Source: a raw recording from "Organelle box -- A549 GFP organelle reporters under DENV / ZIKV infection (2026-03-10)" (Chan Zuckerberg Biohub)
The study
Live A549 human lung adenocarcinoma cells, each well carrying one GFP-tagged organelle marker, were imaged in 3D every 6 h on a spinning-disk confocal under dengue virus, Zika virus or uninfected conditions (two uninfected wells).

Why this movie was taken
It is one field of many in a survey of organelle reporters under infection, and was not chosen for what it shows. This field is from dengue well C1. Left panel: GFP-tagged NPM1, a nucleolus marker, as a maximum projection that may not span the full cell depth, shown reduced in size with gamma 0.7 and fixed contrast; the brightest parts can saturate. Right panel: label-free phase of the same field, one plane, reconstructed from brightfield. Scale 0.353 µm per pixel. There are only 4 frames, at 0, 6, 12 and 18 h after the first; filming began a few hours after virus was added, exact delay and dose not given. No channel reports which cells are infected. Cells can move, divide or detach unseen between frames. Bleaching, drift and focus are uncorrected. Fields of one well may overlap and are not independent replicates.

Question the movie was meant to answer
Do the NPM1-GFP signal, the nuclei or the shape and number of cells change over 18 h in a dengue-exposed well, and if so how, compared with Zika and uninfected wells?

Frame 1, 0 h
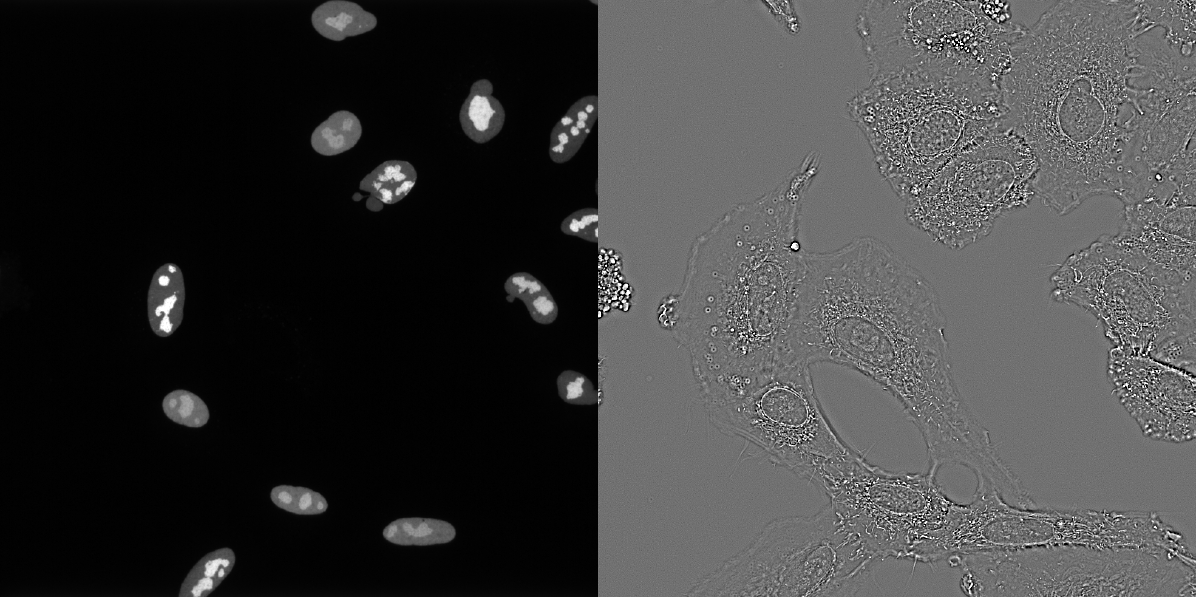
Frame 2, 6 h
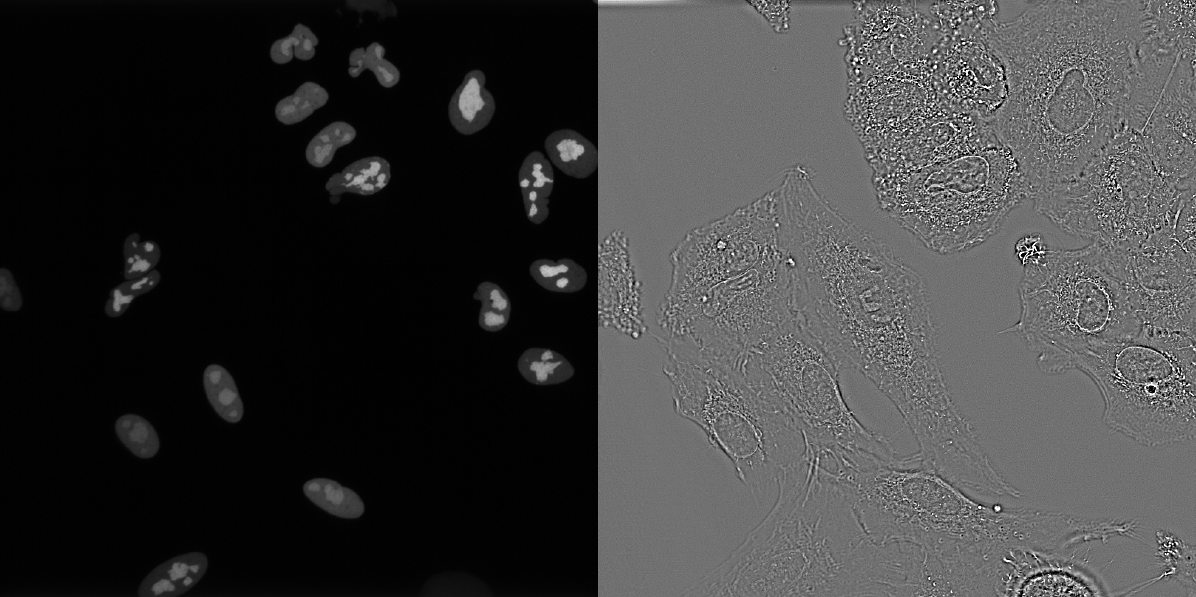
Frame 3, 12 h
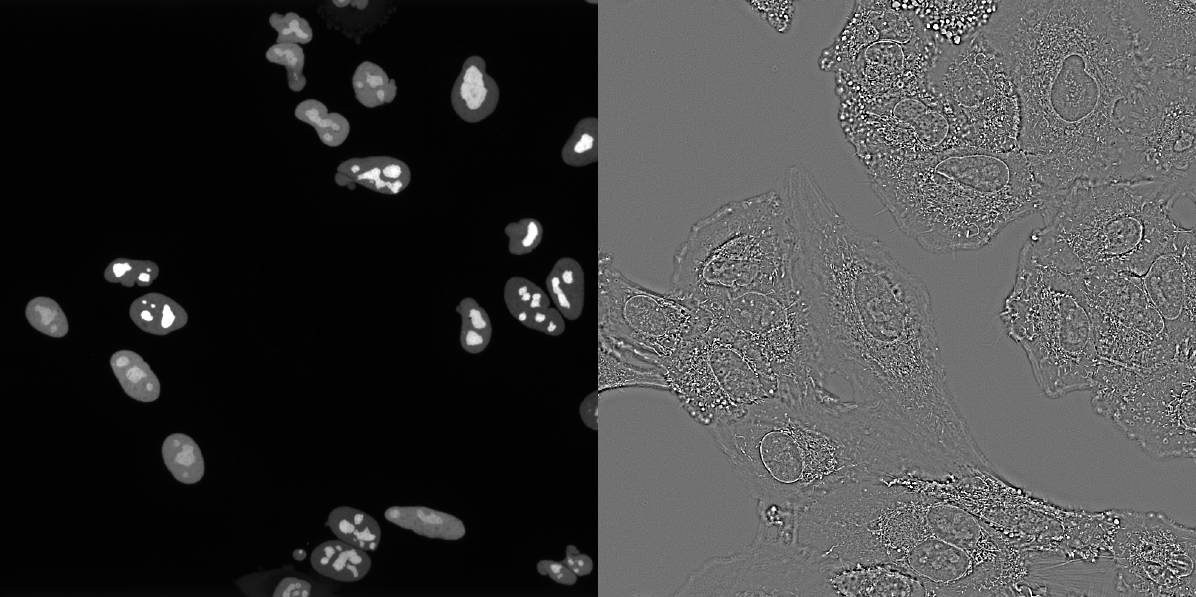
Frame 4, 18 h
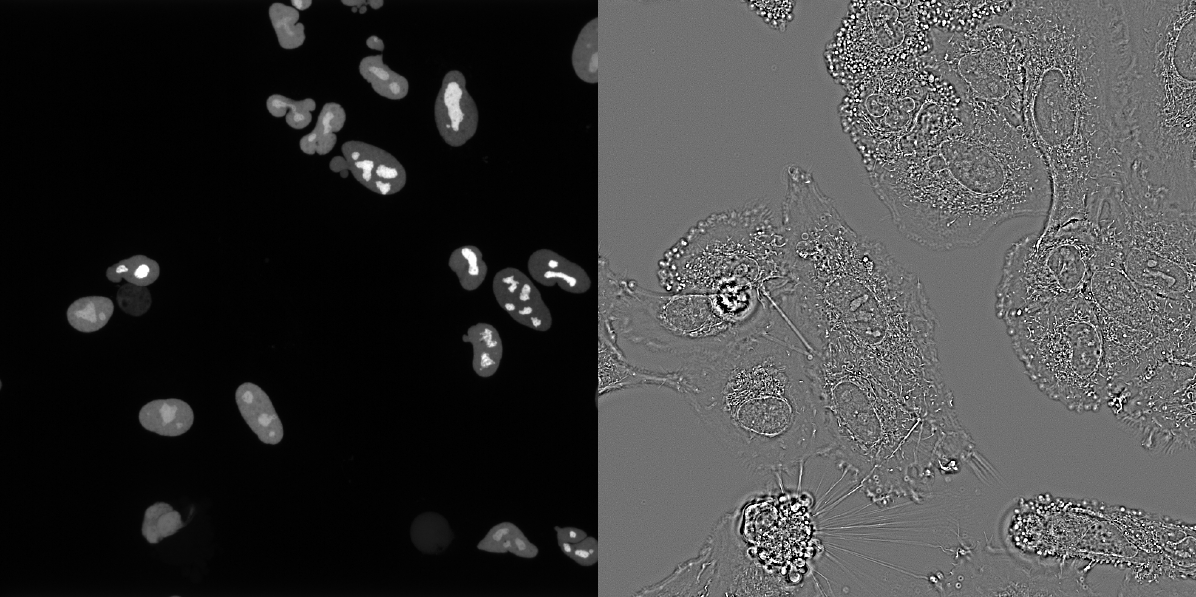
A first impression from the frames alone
Two compact nucleoli become frayed and striated in one nucleus by 18 h while its neighbours' nucleoli stay solid. Seen: this nucleus, recognised by its shape and small bud, holds two solid NPM1 bodies at 0, 6 and 12 h. At 18 h the same two territories look broken into strands and streaks with dark gaps, and the nucleoplasm is not clearly brighter. Adjacent strongly labelled nuclei imaged in the same frame keep solid or discrete nucleoli, so general defocus or exposure does not easily explain it. Known: nucleoli lose cohesion in prophase, and some transcription or kinase inhibitors unravel them into strands. Inference: early prophase is the simplest reading; stress or a virus-linked change in one cell is possible but unsupported. The notes do not describe this change.

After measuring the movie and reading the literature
Solid nucleoli open into strands, once without division
In 3 nuclei from one dengue-exposed well, solid nucleoli turned into ragged networks of strands between 6-hourly frames; 1 of the 3 could be followed afterwards and became solid again without dividing, so the change need not be the start of mitosis, and nothing ties it to the virus.

What is missing comes first: there is no z-stack, DNA dye, infection label or finer time step, so cause is untested, and the main nucleus changes only in its last frame.

The change itself is real. This nucleus, recognisable in 4 of 4 frames, has compact NPM1 bodies at 0, 6 and 12 h and streaked ones at 18 h. No earlier frame is saturated. Interior texture rises from 0.046 to 0.186, first of 178 unsaturated observations in six fields, though a second measure, dark valleys, ranks it only 18th. The nucleoli also shrink, their share of nuclear signal falls from 0.61 to 0.44 and nucleoplasm rises 15%. The nuclear rim stays sharp and neighbours keep discrete nucleoli.

The first reader thought early prophase simplest. A second field of the same well weakens that. DENV_1 nucleus A makes the same move between 0 and 6 h: these two steps are the two largest share falls of 98 matched pairs and the two largest texture gains of 74. A then shows coarse strands at 12 h and separate solid lumps at 18 h, while its area grows from 1863 to 2732 px and its total NPM1 is not halved. Prophase is over within about an hour (established knowledge), so 1 of 3 striated nuclei changed without dividing, if identity holds across 6 h gaps. Its nucleolar share did not recover (0.51), so only the shape re-formed. The third, B, is striated only at 18 h, and its 12 h frame is partly saturated. That the main nucleus behaves like A is inference; prophase stays at about 25%.

Could the projection make this? Possibly, about 12%: its depth is unknown, nuclear totals fall about 9% at onset in both nuclei, and main-field texture medians rise slightly late on. Sharp neighbours and the changed outline argue against it.

Is it dengue? All 3 crisp nuclei lie in the dengue well, but this was counted after the fact in one well (p = 0.041). A threshold gives 5 of 62 dengue and 2 of 81 uninfected observations, p = 0.24, and a third dengue field has none. A virus link is not supported.

No paper accompanies the record. Nearest in print is NPM1-GFP dispersal into globules under CDK inhibition (PMC10723795); chromatin invaginations (PMC13144362) could supply the gaps; flavivirus nucleolar stress is reported as NPM1 reduction in neural cells (PMC5709411). What is left is small: strands within the old territory, once followed to re-formed solid nucleoli. The raw z-stack and minute-scale imaging with DNA and viral labels, scored blind over all 56 fields, would decide.

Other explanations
1) Early prophase (about 25% for this nucleus; also open for B). For: share falls 0.61 to 0.44 and nucleoplasm rises 15%; last frame, outcome unseen. Against: cell still spread, nuclear outline intact, no clear condensed chromatin in phase; look-alike A did not divide. No confirmed prophase nucleus was found to compare with. 
2) Imaging effect (about 12%): movement between planes, or a projection that no longer covers the whole nucleolus, so ordinary gaps show. For: unknown projection depth, no z-stack; phase of DENV_1 at 6 h looks defocused; nuclear total falls 9% in main and in A at onset; median texture of the main field is higher at 12 and 18 h (0.083, 0.085; n = 5, 4) than before. Against: neighbours in the same frames keep discrete nucleoli, target rim equally sharp, DENV_1 medians flat (0.062-0.071), outline and nucleolar share also change. 
3) Dengue-linked nucleolar change (about 8%). For: 3 of 3 crisp nuclei lie in the dengue well; post hoc p = 0.041 by nuclei, 0.014 by observations. Against: post hoc, one well, not independent; threshold test p = 0.24; DENV_7 has none; no infection label. 
4) Post-mitotic reassembly: unlikely for main, whose shape and bud persist; it may explain the uninfected 18 h speckled nucleus at (45,475). 
5) CDK-inhibitor-type disassembly: unlikely; gives small round globules and brighter nucleoplasm.

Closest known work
Nearest opened: PMC10723795: live NPM1-GFP in RPE1 cells; CDK inhibitors disperse NPM1 into small round globules and raise nucleoplasm, Pol I inhibitor concentrates it in remnants. Same marker, loss of solid structure and rise in nucleoplasm; differs in drug cause and in globules rather than strands within the old territory. Left as possibly new: untreated-by-drug A549 nuclei doing this, with 1 nucleus re-forming solid lumps. 
PMC13144362 (opened): Ki-67 keeps nucleoli irregular and chromatin invaginates into them; an ordinary source of dark gaps. The passages read show no solid-to-striated change followed in one nucleus. 
PMC5709411 (opened): Zika infection reduces nucleolar NPM1 in neural cells and dengue capsid disturbs nucleoli in neurons; different cells and phenotype. 
PMC8823707 (abstract only): nucleolar processing factors leave chromatin in earliest prophase; supports the prophase rival. 
PMC3595268 (abstract only): UV moves NPM to nucleoplasm. DRB-type unravelling is a lead from memory; no paper showing it was found, and no searches remained.

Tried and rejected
Saturation masking earlier texture: rejected for the main nucleus, 0 saturated pixels at 0-12 h; not rejected for B at 12 h (109 pixels). General defocus: rejected by rim profile and neighbours. First high-frequency score mostly picked branched or multi-part nucleoli and was replaced by the rim-excluded score. Shuffled, rotated gallery of 226 observations, 216 viewed unlabelled and 10 with movie labels: four crisp observations chosen (main 18 h; DENV_1 6, 12, 18 h), but I had already seen those shapes, so not truly blind. Thresholds for the 5/62 vs 2/81 count were set after seeing the data. Frame-to-frame matching for the 98 pairs is nearest-neighbour and was not checked by eye. Uninfected1_0 at 12 h holds a dim dispersed cell, not usable as a prophase control. Overlap of main with DENV_1/DENV_7: none detected by cross-correlation, without a known overlapping pair to prove the test's sensitivity. DENV_0, ZIKV_9 and two uninfected fields not opened (limit of five).

